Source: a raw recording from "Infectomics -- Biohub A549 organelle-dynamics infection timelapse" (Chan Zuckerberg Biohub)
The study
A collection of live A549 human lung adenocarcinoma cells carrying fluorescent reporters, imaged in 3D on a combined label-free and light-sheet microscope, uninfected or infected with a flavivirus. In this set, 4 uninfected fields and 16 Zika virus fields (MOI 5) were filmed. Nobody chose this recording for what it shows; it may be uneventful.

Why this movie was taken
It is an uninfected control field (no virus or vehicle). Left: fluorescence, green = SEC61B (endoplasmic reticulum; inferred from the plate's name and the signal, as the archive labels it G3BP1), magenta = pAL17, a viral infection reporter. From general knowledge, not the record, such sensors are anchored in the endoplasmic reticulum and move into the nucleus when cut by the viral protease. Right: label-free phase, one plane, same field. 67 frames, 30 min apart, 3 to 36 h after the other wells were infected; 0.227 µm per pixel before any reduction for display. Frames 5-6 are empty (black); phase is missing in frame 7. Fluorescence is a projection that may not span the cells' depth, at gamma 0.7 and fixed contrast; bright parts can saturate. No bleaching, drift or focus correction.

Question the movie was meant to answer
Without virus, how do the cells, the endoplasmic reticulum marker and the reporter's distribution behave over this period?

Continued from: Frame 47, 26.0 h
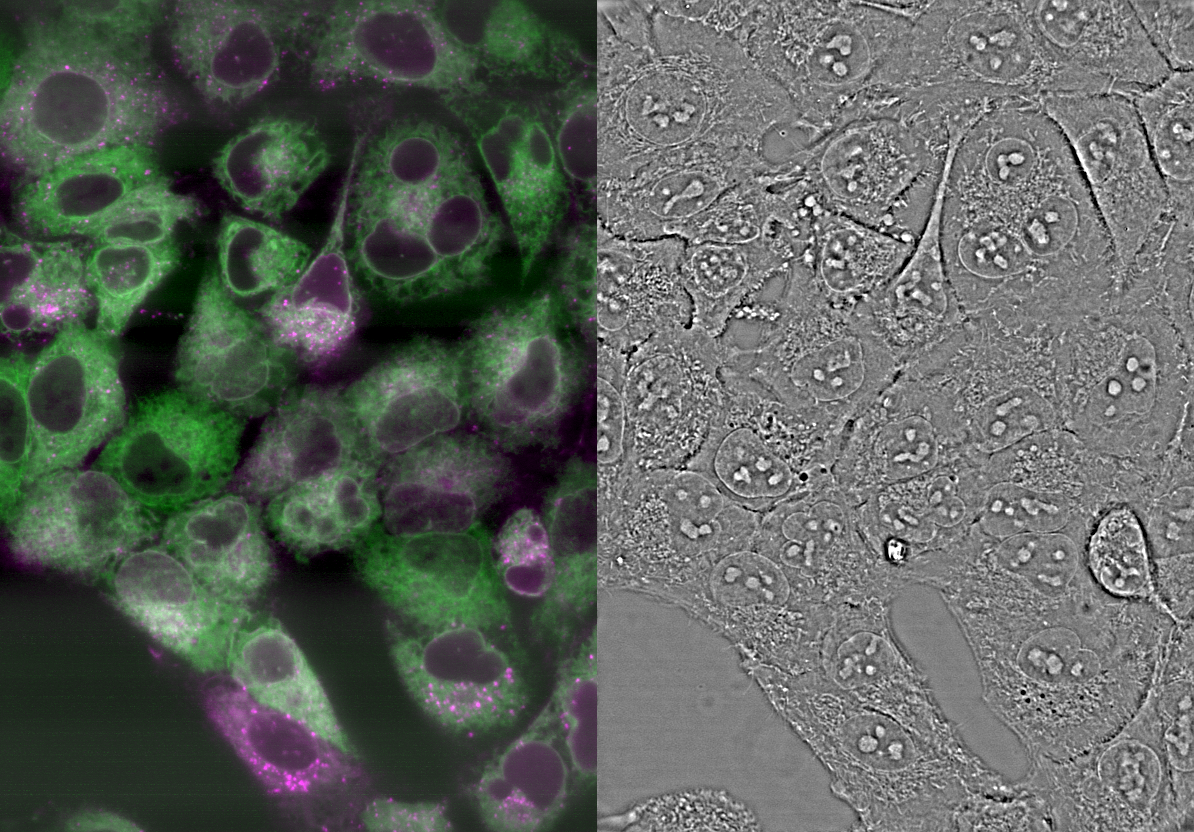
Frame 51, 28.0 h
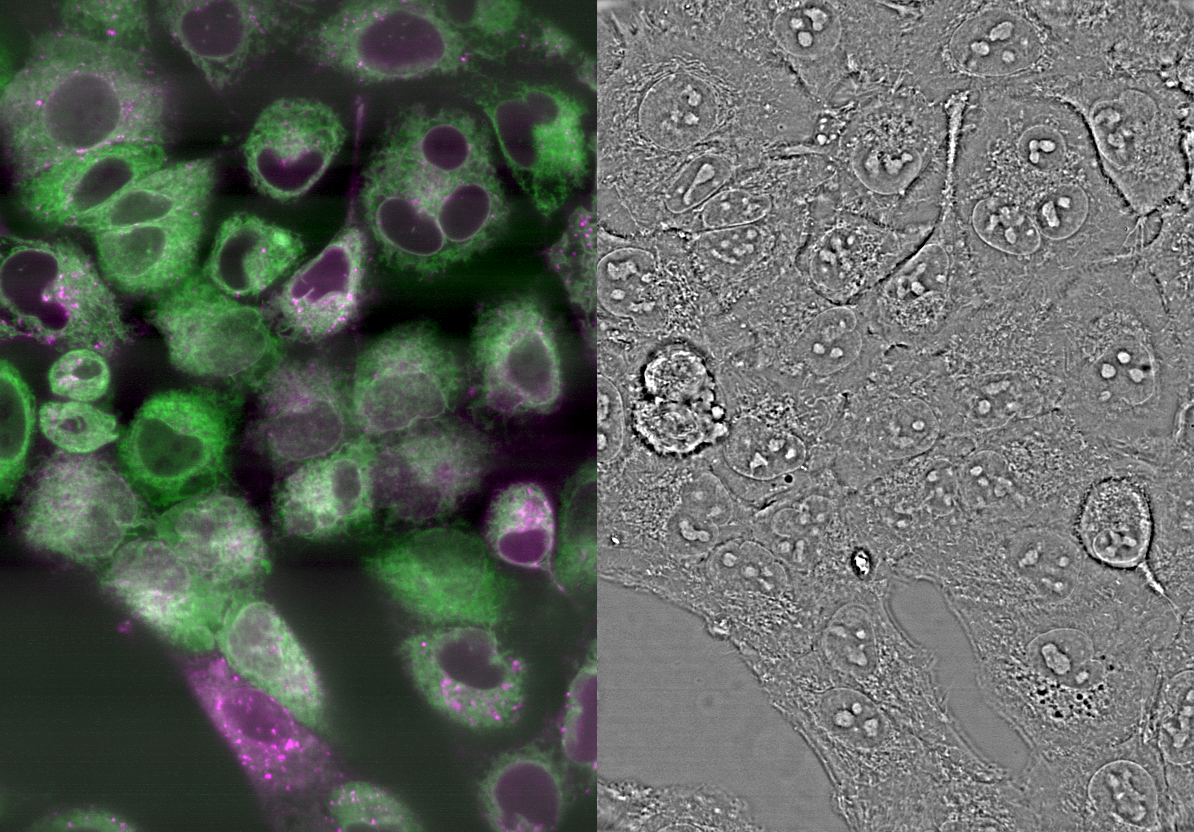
Another cell has gone through mitosis, with the spindle checkpoint probably holding it longer than in the division before. At the left of the sheet, a spread cell with a smooth nuclear rim at 26.0 h is rounding at 26.5 h, with SEC61B-bearing strands where its nucleus was. It stays round for about an hour, its ER wrapped in rings around the clearing and a few reporter puncta scattered around it. By 28.0 h it is two blebbing daughters, without obvious nuclear reporter.

The upper-left daughters have flattened, but lie so close that SEC61B shows no clear boundary between them. Late separation, overlap or fusion all remain possible.

The reporter-rich tapered cell keeps its thin tail attached, and its nucleus gains SEC61B-positive infoldings by 28.0 h. In the large lower-right cell, phase-dark vesicles grow larger or cluster beside the nucleus, perhaps lipid droplets or endocytic vacuoles. The three-nucleus cell stays undivided, with two nuclei pressed together.

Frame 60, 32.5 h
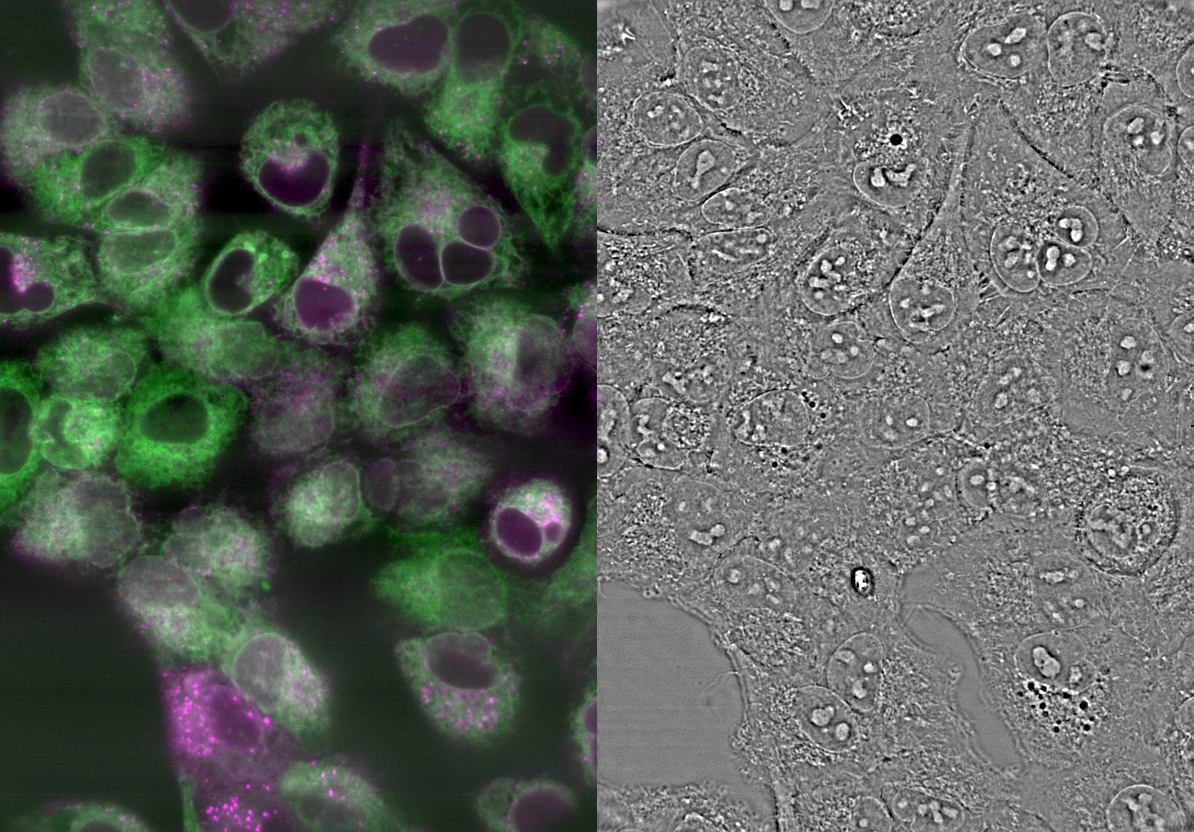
Division continues without virus, and each new pair rebuilds its nuclei quickly. The blebbing daughters at the left have respread by 29.0 h with deeply lobed, SEC61B-rimmed nuclei. Reporter in them is modest, about 0.4 of the cytoplasmic level, but that already matches their mother's nucleus, so import has recovered; the lower remains visibly creased at 32.5 h. A broad upper-left cell keeps its rimmed, reporter-containing nucleus through 29.5 h. By 30.0 h SEC61B strands cross its centre while it is still spread, again placing envelope breakdown before rounding. It is two round daughters at 31.0 h, and both are flat with nucleoli by 32.5 h.

The tapered, reporter-rich cell broadens into its former thread, and puncta now lie between nucleus and tail, suggesting that adhesion held and polarity may have shifted. The three-nucleus cell packs its nuclei together without dividing. The upper-left pair still shows no SEC61B boundary, leaving fusion or failed separation possible.

In the lower-right cell, vesicles enlarge. Their contrast is opposite to dense nucleoli, favouring fluid-filled vacuoles over lipid, though focus can invert contrast.

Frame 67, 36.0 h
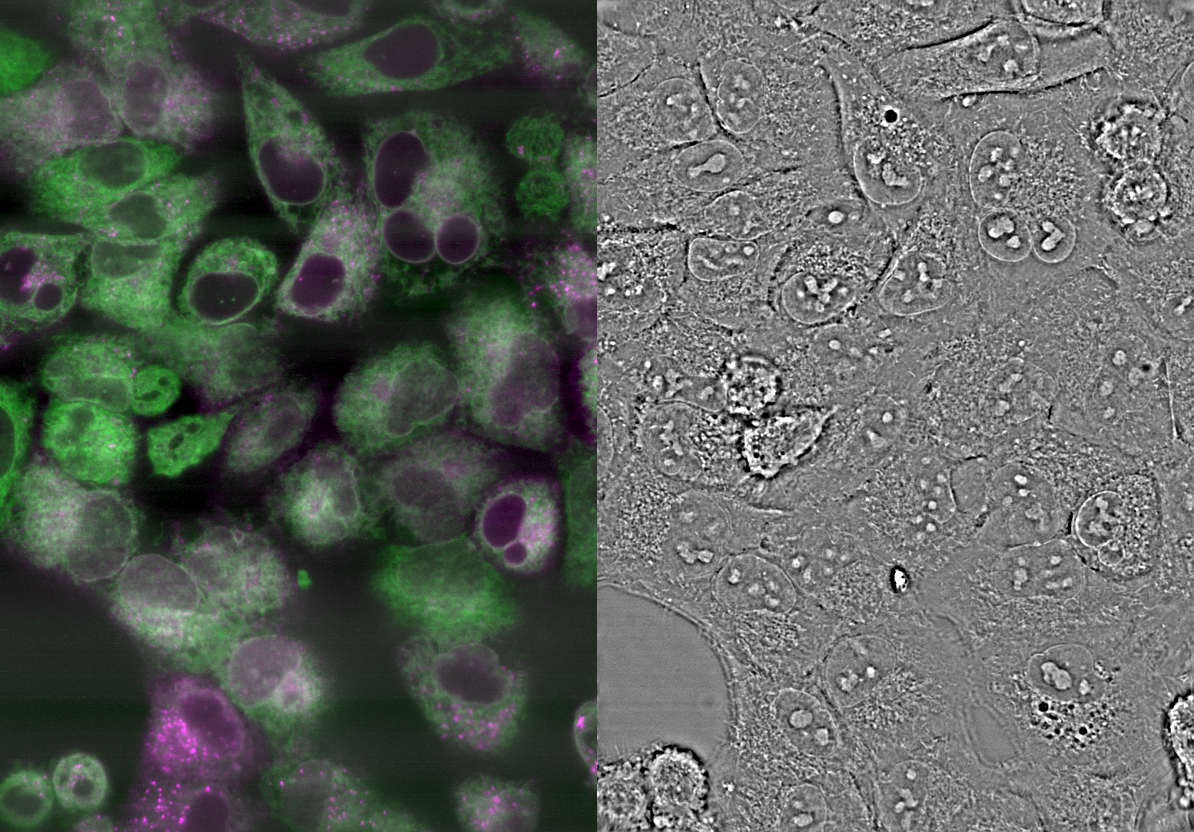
The uninfected cells are still cycling as the movie ends. The strongly SEC61B-expressing, vacuole-bearing cell left of centre is spread with a smooth rim at 34.0 h. At 34.5 h SEC61B strands cross its nuclear area while it is still angular, and at 35.0 h it is round, with ER surrounding a clearing that probably holds spindle and chromosomes. At 36.0 h it is two ragged daughters, one with several ER-free pockets, perhaps nuclear lobes or inherited vacuoles. This cell had stayed in interphase since filming began, so it took more than 31 h to reach mitosis, and vacuoles did not prevent it. At upper right, a notched-nucleus cell goes from interphase at 35.0 h to round at 35.5 h and two compact daughters at 36.0 h. Another pair appears at the lower left, from a cell already round at 34.0 h.

The tapered cell's thread thins and is gone by 35.0 h, so its adhesion finally released. The narrow gap in the sheet shrinks as neighbours spread into it. The three-nucleus cell rearranges its nuclei but stays undivided about 20 h after the apparent failed abscission.

Reporter in established nuclei stays at or below the cytoplasmic level, with no field-wide entry or ER collapse: without virus, mitosis drives its clearest redistributions.

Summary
These uninfected A549 cells migrate, divide and fill much of the open substrate over 33 h, and mitosis repeatedly rebuilds their internal organisation. In interphase, SEC61B marks an ER mesh continuous with the nuclear rim, while reporter occupies the cytoplasm, puncta and, at a lower level, many nuclei. At mitosis the smooth rim breaks down, sometimes while the cell is still spread (20.5, 21.5, 24.0, 30.0, 34.5 h). Cells then retract onto fibres, ER forms layered sheets around a clearing that is probably spindle and chromosomes, and any nuclear reporter is lost, probably by mixing into cytoplasm. Daughters respread, and SEC61B-rimmed nuclei often regain reporter within about an hour (8.0, 9.0, 18.0 h). At least 18 divisions are scattered from 6.5 to 36 h, so the population is asynchronous. One division, begun around 12.0 h, appears reversed by 15.5 h, leaving a three-nucleus cell that is still undivided at 36.0 h. Between divisions, nuclei rotate and fold, puncta gather and disperse, and cells extend and release tails.

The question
The movie answers this clearly in qualitative terms and only partly in quantitative ones. Without virus, cells stay attached and keep dividing, with no field-wide death; one reporter-rich cell loses its spread shape from 19.5 h but keeps intact nuclei. The ER keeps its mesh and nuclear rim, reorganising mainly at mitosis (6.5-8.5, 14.5, 21.0 h). Reporter is already nuclear in many cells at 3.0 h and remains so at 36.0 h, with no field-wide wave of entry, but in the nuclei sampled it stayed at about 0.2-0.9 of the surrounding cytoplasm. In a Zika-infected field of the same set, sampled nuclei reached about one to five times their cytoplasm from 22.5 h, so the useful sign is a nucleus clearly brighter than its cytoplasm; a faint nuclear signal, or a rise soon after division, is not enough. A published sensor of this kind also shows no nuclear increase in uninfected cells [PMC9640912]. Both markers dim together by about 30% per cell area, here and in another control field, so bleaching or changing sampled depth is likelier than reporter-specific loss. Limits are few hand-sampled nuclei, inferred marker identities, the 5.0-5.5 h gap, and varying focus or depth, as at 6.0 h.

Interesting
1. Three nuclei after a failed division (13.0-36.0 h). Chromatin trapped in the bridge, or missegregation, could have blocked abscission; chromatin bridges can make furrows regress in other cells [PMC8699595]. I am fairly confident that the daughters rejoined, less so of the cause. Label chromatin, plasma membrane and midbody at short intervals, and test for p53-p21 arrest.

2. Notched nuclei with mobile puncta (3.0-14.5 h). Puncta gather where the envelope indents, and SEC61B-positive folds cross the nucleus before mitosis. Centrosome position and dynein pulling could link these. The association is clear in one cell, but the cause is a guess. Label centrosomes and lysosomes, then inhibit dynein or depolymerise microtubules.

3. A slow, vacuolating cell (3.0-36.0 h). One strongly SEC61B-expressing cell stays in interphase for more than 31 h, gathers phase-dark vacuoles from about 15 h, and still divides by 36.0 h; a second cell gathers similar vacuoles from about 25 h. Confidence is high for the timing, low for any link between vacuoles, SEC61B level and slow cycling. Combine a cell-cycle reporter with a fluid-uptake tracer and a lysosome marker, across many cells of known SEC61B level.

